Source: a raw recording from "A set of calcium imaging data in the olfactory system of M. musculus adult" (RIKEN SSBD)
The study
In vivo two-photon GCaMP imaging of the adult mouse olfactory system, from sensory neurons to mitral/tufted cells, comparing activity during nasal airflow and during odors at several dilutions.

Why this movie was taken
It is one trial of a concentration series that includes benzaldehyde, valeraldehyde and blank trials; it was not chosen for what it shows. The mouse is tracheotomized, with artificial sniffing (one cycle per 0.6 s, inferred). GCaMP3 (brighter when calcium rises) reports mitral/tufted cells, inferred to be dendrites in glomeruli. Odor: benzaldehyde 1:900, inferred from the label 'Bz900'. Stimulus times are not recorded; onset at about 55 s is inferred from sampled trials of the series, and the offset is not given. Both panels show the same 501 x 24 µm strip (0.66 µm per pixel, enlarged 3x). Top: gray fluorescence, lightly smoothed. Bottom: dF/F against the mean of 48-53 s, 4 µm blur: black no change, red +30%, yellow +80%, white +150% or more, blue -25%, cyan -50%. 198 frames, 0.111 s apart, each the mean of 3 scans, cover 48.0-69.8 s of a 73 s recording. Averaging limits detail within a sniff; motion, bleaching and detector offset are not corrected.

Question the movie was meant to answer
Does fluorescence in this strip change around the inferred odor time, and if so where, when and in which direction?

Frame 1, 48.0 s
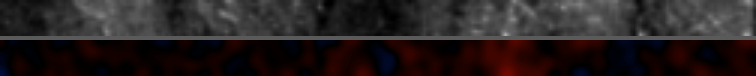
Mitral and tufted cells, the output neurons of the olfactory bulb, are at rest before the odor, their calcium close to its pre-odor average. GCaMP3 fills what are probably their apical dendritic tufts: brighter patches with fine bright processes, separated by dimmer stretches, fit several glomeruli cut by this narrow strip, although their borders cannot be drawn with confidence from one frame.

In the mouse, each glomerulus collects axons from sensory neurons expressing one odorant receptor. Those axons release glutamate onto the tufts, and local interneurons inhibit both the axon terminals and the tufts. Calcium entering through glutamate receptors and voltage-gated channels brightens GCaMP3, while inhibition can lower it below rest. Because sensory neurons can also respond to the pressure of airflow, artificial sniffing through the tracheotomized animal's nose may itself maintain some rhythmic activity. The trial asks which glomeruli benzaldehyde excites or suppresses on top of that.

Now the tufts show only weak deviations in both directions. The strongest is a rise of about 8%, locally up to 13%, in the patch just beyond the broad dim stretch (the gap) in mid-strip. It could be sniff-driven or spontaneous activity; one frame cannot separate these.

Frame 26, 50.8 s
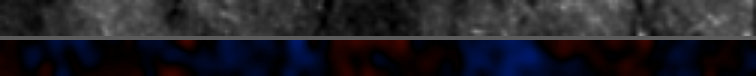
The mitral and tufted cells stay at rest, but those just beyond the mid-strip gap already pulse with the artificial sniff. The part of that patch farther from the gap peaks at about 48.1, 48.8, 49.3, 49.9 and 50.6 s, roughly 0.6 s apart, swinging between about 10% below and 13% above its average; the low at 50.8 s is one of its troughs. Airflow-driven glutamate release is the likely cause, since sensory neurons are mechanosensitive and bulb output neurons lock to breathing without added odor (PMC7378796).

The patch on the near side of the gap follows a slower course. It rises by about 10%, locally 16%, at 50.0 s, fades within half a second and is slightly low at 50.8 s. Because the whole patch changes together, spontaneous or shared sensory drive to one glomerulus is plausible. Fine processes hold their positions, so sideways movement explains little.

These patch-wide swings of up to about 13% set the variability that an odor response must exceed or outlast.

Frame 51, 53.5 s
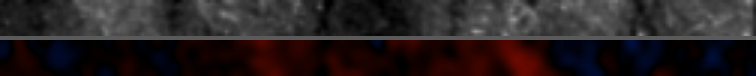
Before the inferred odor onset, the mitral and tufted tufts keep fluctuating around rest, and those just beyond the mid-strip gap continue to follow each sniff. Their calcium is low at 50.9, 51.4, 52.0, 52.6 and 53.2 s and raised at 51.1, 51.8, 52.3, 52.9 and 53.5 s, one swing about every 0.6 s and mostly 5-17% from trough to peak. So regular a rhythm makes airflow-driven input from sensory neurons the probable cause. A blank trial of the same series shows the same rhythm in this patch.

The patch on the near side of the gap behaves differently, staying mostly 5-8% low from 50.9 to 51.5 s and again at 53.2-53.3 s, then rising about 4% by 53.5 s. Its glomerulus may receive weaker airflow drive or more local inhibition, although its earlier brightening also raised the baseline average.

The present small rise includes both patches and, weakly, the gap, but not the outer part of the far patch or the strip's ends. That selectivity favors airflow drive shared by some glomeruli over a general shift of focus.

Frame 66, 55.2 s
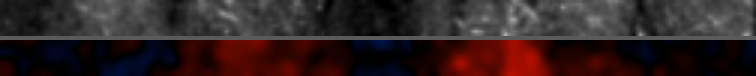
Mitral and tufted dendrites just beyond the mid-strip gap begin to rise above their sniff-linked swings, possibly as the first benzaldehyde-evoked input arrives. Sniff troughs fall at 53.9, 54.4 and 55.1 s, and the peaks between them reach only 6-9%. At 55.2 s calcium jumps to about 12-19% in one frame, a little beyond any earlier peak in this trial, although the blank trial contains airflow-linked peaks of about 20% in the same patch.

The near patch dips 7% at 54.0 s, rises to about 13% at 54.8 s, falls back to 3% at 55.1 s and is near 8% now. That brief rise starts before the inferred odor time and does not last, so it is probably spontaneous or airflow-driven.

The gap, the outer part of the far patch and both ends stay near rest, and fine processes hold their places, so the rise at 55.2 s belongs to particular tufts. One frame cannot tell an odor onset from a strong sniff; persistence would.

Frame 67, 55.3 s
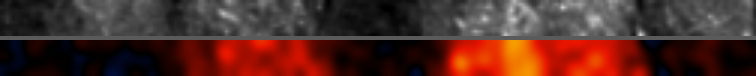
Mitral and tufted tufts beyond the mid-strip gap have fired into a strong calcium rise, well clear of the pre-odor swings and probably the start of the benzaldehyde response. Within a single 0.11 s step, calcium there climbs from about 12-19% to 34-52% above rest on the side toward the gap. Such a jump fits sensory axons releasing glutamate nearly synchronously, with dendritic depolarization and spikes then opening voltage-gated calcium channels.

The side of this patch farther from the gap was almost at rest at 55.2 s and now joins in at about 28%, ending at a sharp outer border. The active region is about 130 µm wide. Mouse glomeruli have a median effective diameter near 78 µm (PMC12686850), so two neighbors recruited slightly apart are more likely than one. The near patch rises less, to about 20%, while the gap and both ends stay near rest.

Fine processes brighten in place, making tissue movement a weak explanation. In the blank trial no patch exceeds about 20% at this time, so a strong airflow burst alone is unlikely.

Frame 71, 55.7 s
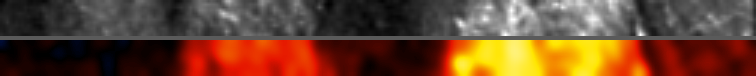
The mitral and tufted tufts on both sides of the gap now hold calcium well above resting swings for several frames, which strengthens the case for a benzaldehyde response. The near patch, including its previously weak outer margin, jumps to about 43-51% by 55.4-55.5 s, then falls to about 32%.

Beyond the gap, two parts keep different time. The inner part peaks at 55.4 s, sags, then surges to roughly 70-95% at 55.7 s. The outer part climbs later, to about 82-85% at 55.5-55.6 s, and eases to 67% as the inner part surges. This favors two neighboring glomeruli over one, although early-firing tufted and later-firing mitral dendrites could also contribute. The inner part's second rise comes one sniff after its first, so it is probably the next sniff's glutamate release adding to calcium not yet cleared.

The patch past the outer border starts later, rising to about 14% at 55.7 s, well outside its own quiet pre-odor range of about 3%. In the blank trial the same patch also begins to rise at about this time, so its response need not be to benzaldehyde.

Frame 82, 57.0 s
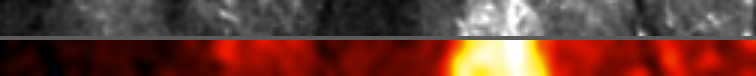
Neighboring mitral and tufted tufts are now parting company: one group sustains its calcium response while the others lose theirs, strongly favoring two glomeruli beyond the gap, each about 60 µm wide here. The inner one climbs to about 100-130% by 56.0 s and holds, rippling with each sniff, its core between about 117% and 141%. The outer one peaks near 120% at 56.1-56.2 s, then falls to about 35% by 56.7 s and 23% by 57.0 s.

The near patch also peaks at 56.1 s, at about 58%, gives a much smaller peak of 31% one sniff later and fades to about 20%. The falls are probably GCaMP3 decay after excitation drops, perhaps through local inhibition or sensory-neuron adaptation. Odor ending alone would not readily explain the inner glomerulus staying high, although its own input or calcium clearance could differ.

The dim gap joins in more slowly, rising to about 10-22%, beyond its resting swings of about 6%. The patch past the outer border pulses at about 15-31%. Because that patch also rises by about 7-15% in the blank trial, much of its response may come from airflow or residual odor.

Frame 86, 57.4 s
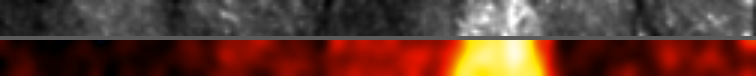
The mitral and tufted tufts of the outer glomerulus are now almost back to rest, while the inner one holds its large response and is passing through a sniff trough. The outer tufts slide smoothly from about 23% to 8%, with no renewed peak although two sniffs have passed since 56.2 s. That fits GCaMP3 decay with little new excitation, from adaptation or local inhibition.

The inner tufts peak near 137% in their core at 57.1 s and dip to 114% at 57.4 s, the same swing as in earlier cycles. Because the indicator cleared quickly next door, this plateau probably needs continued calcium entry.

The near patch hovers between 14% and 19%, and the patch past the outer border dips with the inner tufts, from 27% to 16%. The dim gap rises to about 30% at 57.2 s and then eases. This is several times its resting swing, fills the stretch between sharp borders and peaks about 0.1 s after the inner tufts, so stray light from them is a poor explanation. In a stronger benzaldehyde trial of this series the same stretch responds as one sharply bordered unit, so it is probably a dimly labeled glomerulus.

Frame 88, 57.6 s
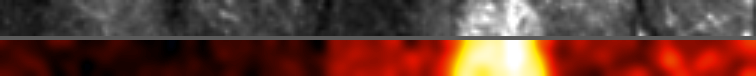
The inner glomerulus's mitral and tufted tufts are holding their calcium plateau and rising again with the next sniff, while the near patch finishes its decay. The inner core returns from about 114% to 134% over two successive frames. A renewed rise while the near patch falls from about 14% to 6% favors continued glutamate drive and calcium entry over slow clearance alone.

The outer glomerulus edges up from 8% to about 18%, and the patch past its border from 16% to about 25%. The outer change is small. The patch past the border is far above its own resting swings and rises in step with the inner tufts, as expected if each sniff drives it too; because it pulses this way in the blank trial as well, benzaldehyde is not needed to explain it.

The dim gap stays near 20% as the near patch fades, so that patch's stray light is an unlikely source. Weak, continuing input to a dimly labeled glomerulus fits better.

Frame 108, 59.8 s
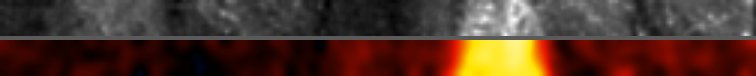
The inner glomerulus's mitral and tufted tufts keep firing, the only large benzaldehyde response left, while the dim gap and the patch past the outer border continue weakly. For 2.2 s after 57.6 s the inner tufts stay roughly 70-135% above rest, whereas the outer glomerulus lost most of its signal within about a second. Slow calcium clearance is therefore unlikely, and continued glutamate release is probable.

The plateau ripples with every sniff. Its core peaks at 57.7, 58.3, 58.8 and 59.5 s near 128-134%, with troughs at 58.0, 58.6, 59.2 and 59.7 s that sink slowly from 106% to about 94-98%. Each sniff therefore probably tops up calcium before it clears.

The outer glomerulus makes one brief bump to 25% at 57.7-57.8 s and then hovers near 10-20%. The gap pulses between about 11% and 29%, peaking roughly 0.14 s after the inner tufts, which again argues against stray light and suggests glomeruli driven at different sniff phases. The patch past the border pulses at 11-28%, against 7-21% in the blank trial, so most of its activity is probably not evoked by benzaldehyde.

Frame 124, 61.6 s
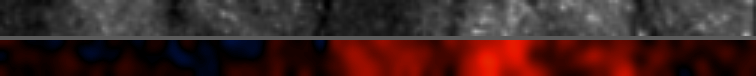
The inner glomerulus's mitral and tufted tufts lose most of their calcium response, probably because odor-driven glutamate release has stopped. They first keep the sniff ripple, with the core peaking near 120% at 60.1 and 60.7 s and dipping to 88% at 60.4 s. The next peak, near 61.2 s, nearly fails, reaching only 90%, and calcium then falls to about 20-25% by 61.6 s.

The fall has a time constant of roughly 0.4 s, similar to the outer glomerulus's earlier fall, so the plateau needed continued input. Benzaldehyde ending after about 6 s would explain the abrupt loss. Its offset is unrecorded, but responses in other glomeruli and other odor trials of this series also collapse near 61.2-61.5 s, which favors odor removal over adaptation particular to this glomerulus.

The gap remains about 15-20% up through this collapse, with a sharp edge against the near patch. This again argues against stray light and fits a weakly driven, dimly labeled glomerulus. The patch past the outer border falls from about 13% to 4%, and the near patch stays close to rest.

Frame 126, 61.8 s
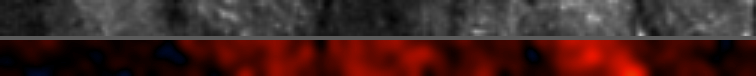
The inner glomerulus's mitral and tufted tufts have nearly finished losing their response, falling from about 20-25% to 15% and then 5-8% above rest in two steps. The earlier collapse therefore continues without a renewed sniff peak, as expected if odor-driven glutamate release has stopped. The steps follow the same smooth decay as before, so calcium clearance and indicator decay are enough to explain them.

Meanwhile, the outer glomerulus and the near patch rise slightly, from about 12% to 19% and from 2% to 11%. A sniff could be driving both, or they could be rebounding as inhibition linked to the inner glomerulus fades. Both changes are no larger than this tissue's swings without odor. The outer rise is strongest near its sharp border, but fine processes stay in place, so displacement is a weak explanation.

The dim gap stays near 15% although the inner glomerulus is almost at rest, further excluding stray light from it.

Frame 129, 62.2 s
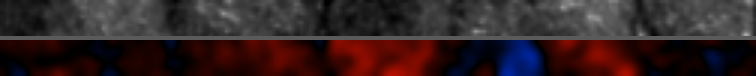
The inner glomerulus's mitral and tufted tufts go past recovery and dip below rest, perhaps because the drive that sustained them at rest is now reduced. A small low spot beside the outer glomerulus at 61.8 s deepens over successive frames to roughly 10-15% below baseline by 62.2 s and spans about 25 µm, while the rest of this glomerulus settles near rest. GABA from local interneurons, calcium-activated potassium currents after prolonged firing, or weaker release from adapted sensory axons could each lower the airflow-driven calcium included in the baseline. Because fine processes stay in place, a sideways shift is unlikely, but slight focus drift is possible. The dip is still comparable with pre-odor sniff troughs, so it must persist before suppression can be claimed.

The near patch and outer glomerulus stay raised at 61.9 s, then ease to about 7% and 10%. Their brief rise fits a weak sniff better than lasting rebound. The gap remains near 15-20%.

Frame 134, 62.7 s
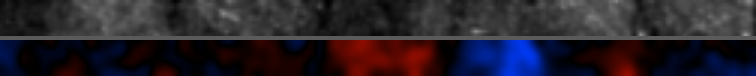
The inner glomerulus's mitral and tufted tufts are sinking further below rest, and their sniff pulses have disappeared, which strengthens the case for suppression after the response. The part beside the outer glomerulus deepens from about 10% to 19% below baseline, locally 23%, and the side toward the gap follows to about 8%, so most of the roughly 55 µm glomerulus is now low. The dip has lasted about 0.8 s, longer than one sniff, yet no sniff peak interrupts it, although before the odor this part swung by about 10-15% in each cycle.

The dip stays within the glomerulus that had fired longest and ends sharply at its outer neighbor, while fine processes hold their places. That favors a local cause: GABA from interneurons, potassium currents after prolonged firing, or adapted sensory axons releasing less airflow-driven glutamate. Loss of the sniff pulses fits reduced sensory drive or strong inhibition better than focus drift, which should dim the whole neighborhood.

The near patch and the outer glomerulus settle near rest, and the gap stays about 12% up.

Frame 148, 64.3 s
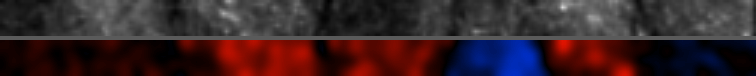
The inner glomerulus's mitral and tufted tufts stay suppressed and silent to the sniff, while neighbors keep fluctuating, so a lasting local depression after the odor response is now likely. Their part beside the outer glomerulus holds almost flat at 20-22% below baseline through 64.0 s and then eases to about 16%, as the side toward the gap stays near 8%. The deficit has outlasted about three sniffs, and the regular 0.6 s pulses seen before the odor are missing until 64.2 s.

The near patch rises about 13-15% at 63.2, 63.7 and 64.3 s, with lower values between, and the gap still pulses by a few percent. Airflow-driven glutamate release therefore still reaches neighboring glomeruli. The outer glomerulus rises to about 13% by 64.3 s, with its fine processes brightening in place.

Opposite changes side by side make bleaching or uniform focus drift poor explanations. In other bulb recordings, suppressed mitral/tufted calcium was nearly always matched by suppressed glutamate input (PMC8059884), so adapted or inhibited sensory axons are a leading guess. Interneuron inhibition of the tufts and potassium currents cannot be excluded.

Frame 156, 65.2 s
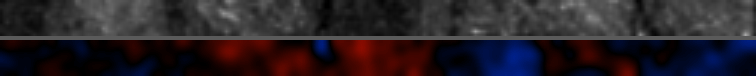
The inner glomerulus's mitral and tufted tufts are still suppressed, but the depression is becoming shallower and the sniff pulses are returning. Their calcium falls back to about 18-19% below baseline at 64.5-64.6 s, so the easing at 64.3 s was not steady recovery. It then rises to only about 6% below at 64.9-65.0 s before slipping to roughly 10% by 65.2 s. The deficit has now lasted about 3 s.

The peaks at 64.4 and 64.9 s and the trough at 64.5 s with the renewed drop at 65.2 s are each about one sniff apart. Airflow-driven glutamate release, growing back as inhibition or axon adaptation fades, would explain this; movement is unlikely because fine processes stay in place.

The near patch follows its own course, peaking near 19% at 64.5 s and easing to about 6%, while the outer glomerulus falls from 13% to about 2%. These remain resting-range swings, with no renewed odor-sized response.

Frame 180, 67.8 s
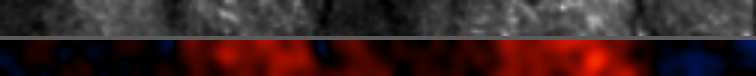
The inner glomerulus's mitral and tufted tufts come out of suppression, and then the outer glomerulus becomes active with them. The inner core climbs unevenly from about 10% below baseline at 65.2 s, still dipping to 11% below in a sniff trough at 65.8 s, and is within a few percent of baseline from about 66.1 s. By 67.4 s its outer side is about 11% above rest, reaching 16% by 67.8 s, while the side toward the gap is near 5%. The deficit therefore lasted about 4 s and was reversible, which argues against bleaching.

The outer glomerulus climbs to about 20%, with one spot near 35-40% where fine processes brighten in place. Only that spot stands out clearly, perhaps a few strongly driven dendrites. The near patch also rises, to about 14%, so shared airflow-driven glutamate release is plausible, with fading inhibition or recovering sensory axons letting the inner tufts respond. Post-inhibitory rebound is possible, but would not readily explain the other patches.

The gap peaks near 16% at 66.8-66.9 s, then falls to about 5% as both neighbors rise, so diffuse signal is unlikely.

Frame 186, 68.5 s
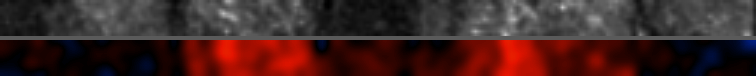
The inner glomerulus's mitral and tufted tufts fire a brisk, small calcium burst, so the part that had been most suppressed can respond again. That part, beside the outer glomerulus, fades from about 16% above rest at 67.8 s to 8% at 68.1-68.3 s, then climbs to 17% and 26% at 68.4 and 68.5 s. Fine processes stay in place, making displacement unlikely. The two highs are about 0.7 s apart, close to one sniff, so airflow-driven glutamate release is probable now that inhibition or axon adaptation has faded. The burst is about twice the pre-odor sniff peaks but remains far below the odor plateau.

The near patch rises to about 24% at 68.0 s, dips to 14%, and returns to about 20% at 68.5 s, roughly together with the inner jump. The outer glomerulus instead declines from 20% to about 10%, its bright spot fading too. Airflow therefore probably drives these glomeruli with different strength or timing, though spontaneous activity remains possible.

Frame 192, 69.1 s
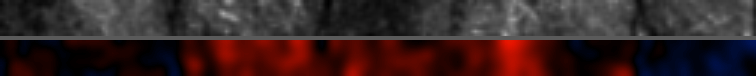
The near patch's mitral and tufted tufts fire the largest burst seen since the odor response, while the inner glomerulus keeps pulsing at about the sniff interval. Near-patch calcium climbs to about 31% above rest at 68.7 s, locally 44%, stays at 25-28% through 68.9 s, then falls to about 12% by 69.1 s. The burst fills the patch between sharp borders with fine processes in place, so shared glutamate input is more likely than movement.

The inner glomerulus's outer side falls from about 27% to 14% at 68.9 s, then returns to 21% by 69.1 s. Its highs at 67.8 and 68.6 s and this renewed rise keep the airflow interpretation; near-patch highs follow the first two by 0.1-0.2 s, perhaps reflecting different input timing. The outer glomerulus sinks to near rest.

This late burst is about half the near patch's 58% peak after odor onset. It exceeds the blank trial's largest near-patch swing, about 20%, so non-odor activity in this patch can be sizable. But the near patch stays at rest just after 55 s in the blank and responds more strongly to stronger benzaldehyde, so its earlier response was probably odor-driven.

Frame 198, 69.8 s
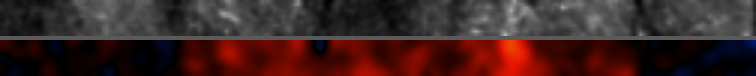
The inner glomerulus's mitral and tufted tufts build on their sniff-spaced pulses as the movie ends. Its outer side stays near 22-26% above rest through 69.6 s, with only shallow troughs, then reaches about 31%, locally 41%, at 69.7-69.8 s. Airflow-driven glutamate release remains the likely cause, with calcium perhaps not fully clearing between sniffs. The once-suppressed dendrites now exceed their pre-odor sniff peaks, which could mean recovered drive or mild rebound, yet stay far below their odor plateau.

The near patch does not repeat its burst, staying near 10-12%, while the outer glomerulus creeps up to about 8%.

Across this trial, the inner glomerulus gives the strongest evidence for benzaldehyde: about 6 s of excitation, then about 4 s of suppression during which its sniff pulses vanished and returned. The outer glomerulus and the near patch responded briefly, and the dim gap weakly throughout. A blank trial lacks all of these responses at the onset time, which supports the odor as their cause. The patch past the outer border rises in the blank as well, so its activity is not clearly due to benzaldehyde.

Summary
Mitral and tufted dendrites receive odor-driven glutamate from sensory axons within glomeruli, while local interneurons restrain them; GCaMP3 reports the resulting calcium. From 48 to 55 s the tufts fluctuate by up to about 13%, and those of the inner glomerulus beyond the mid-strip gap pulse every 0.6 s, so airflow probably drives them. At 55.3 s two adjoining glomeruli beyond the gap, each about 60 µm wide, rise sharply, and the near patch follows more weakly. The outer glomerulus peaks near 120% at 56.1-56.2 s and is almost at rest by 57.4 s; the near patch peaks at about 58% and fades by 57.6 s. The inner glomerulus holds roughly 65-140% until about 61 s, rippling with each sniff, which suggests continued input. It collapses by 61.8 s, then lies 8-22% below baseline, returning by about 66 s. Its sniff pulses vanish between about 62.3 and 64 s and then grow back. From 67.8 s it pulses again, reaching about 31%, while the near patch bursts to 31% at 68.7 s. The dim gap, probably a dimly labeled glomerulus, stays about 10-30% up from 56 s and fades slowly after 62 s.

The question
Answered for this trial, with causation still inferred. Fluorescence clearly changes around the inferred odor time. The first rise well beyond resting swings comes at 55.3 s, and at 55.7 s both glomeruli beyond the gap and, more weakly, the near patch are raised. The inner glomerulus rises for about 6 s, is falling at 61.6 s and lies below baseline from about 62 to 66 s. The outer one and the near patch rise for under 2 s. In a blank trial of the series none of these responds like this: swings there reach about 20% (27% late in the outer glomerulus). All three respond more strongly to benzaldehyde 1:100. The gap's sustained 10-30% rise is also absent from the blank and reaches about 100% at 1:100. The patch past the outer border is different: it pulses at 10-30% from 55.7 to 61.5 s, but also at 7-21% in the blank, so airflow or residual odor may explain most of it. The end nearest the near patch rises by only 3-8%, about as in the blank. Stimulus times are unrecorded, and these are single trials.

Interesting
1. The glomerulus excited longest is then suppressed for about 4 s, with a sharp border against its neighbor (64.3 s), and loses its sniff pulses while neighbors keep fluctuating. The dip returns after benzaldehyde 1:100 and valeraldehyde 1:100, so focus drift is unlikely. Weaker release from adapted or inhibited sensory axons fits well, since mitral/tufted suppression elsewhere mostly follows reduced glutamate (PMC8059884); inhibition of the tufts or potassium currents remain possible. I am confident of the dip, unsure of its cause. Presynaptic or glutamate imaging and GABA-receptor block would help.

2. Adjoining glomeruli start almost together, but one is transient and one sustained. They could differ in receptor affinity, adaptation or inhibition. At 1:100 the inner one also declines before the odor ends, so its time course depends on concentration. Imaging sensory axons and mitral/tufted tufts together across the dilution series would separate adaptation from inhibition.

3. The dim gap is probably a glomerulus rather than empty space: it peaks about 0.14 s after the inner glomerulus during odor, is still raised at 61.6 and 64.3 s after its neighbor collapses, and forms its own sharply bordered unit in other trials. Different sniff timing in neighbors may help code the odor. My confidence is moderate; a glomerular marker and sniff-time records would test it.

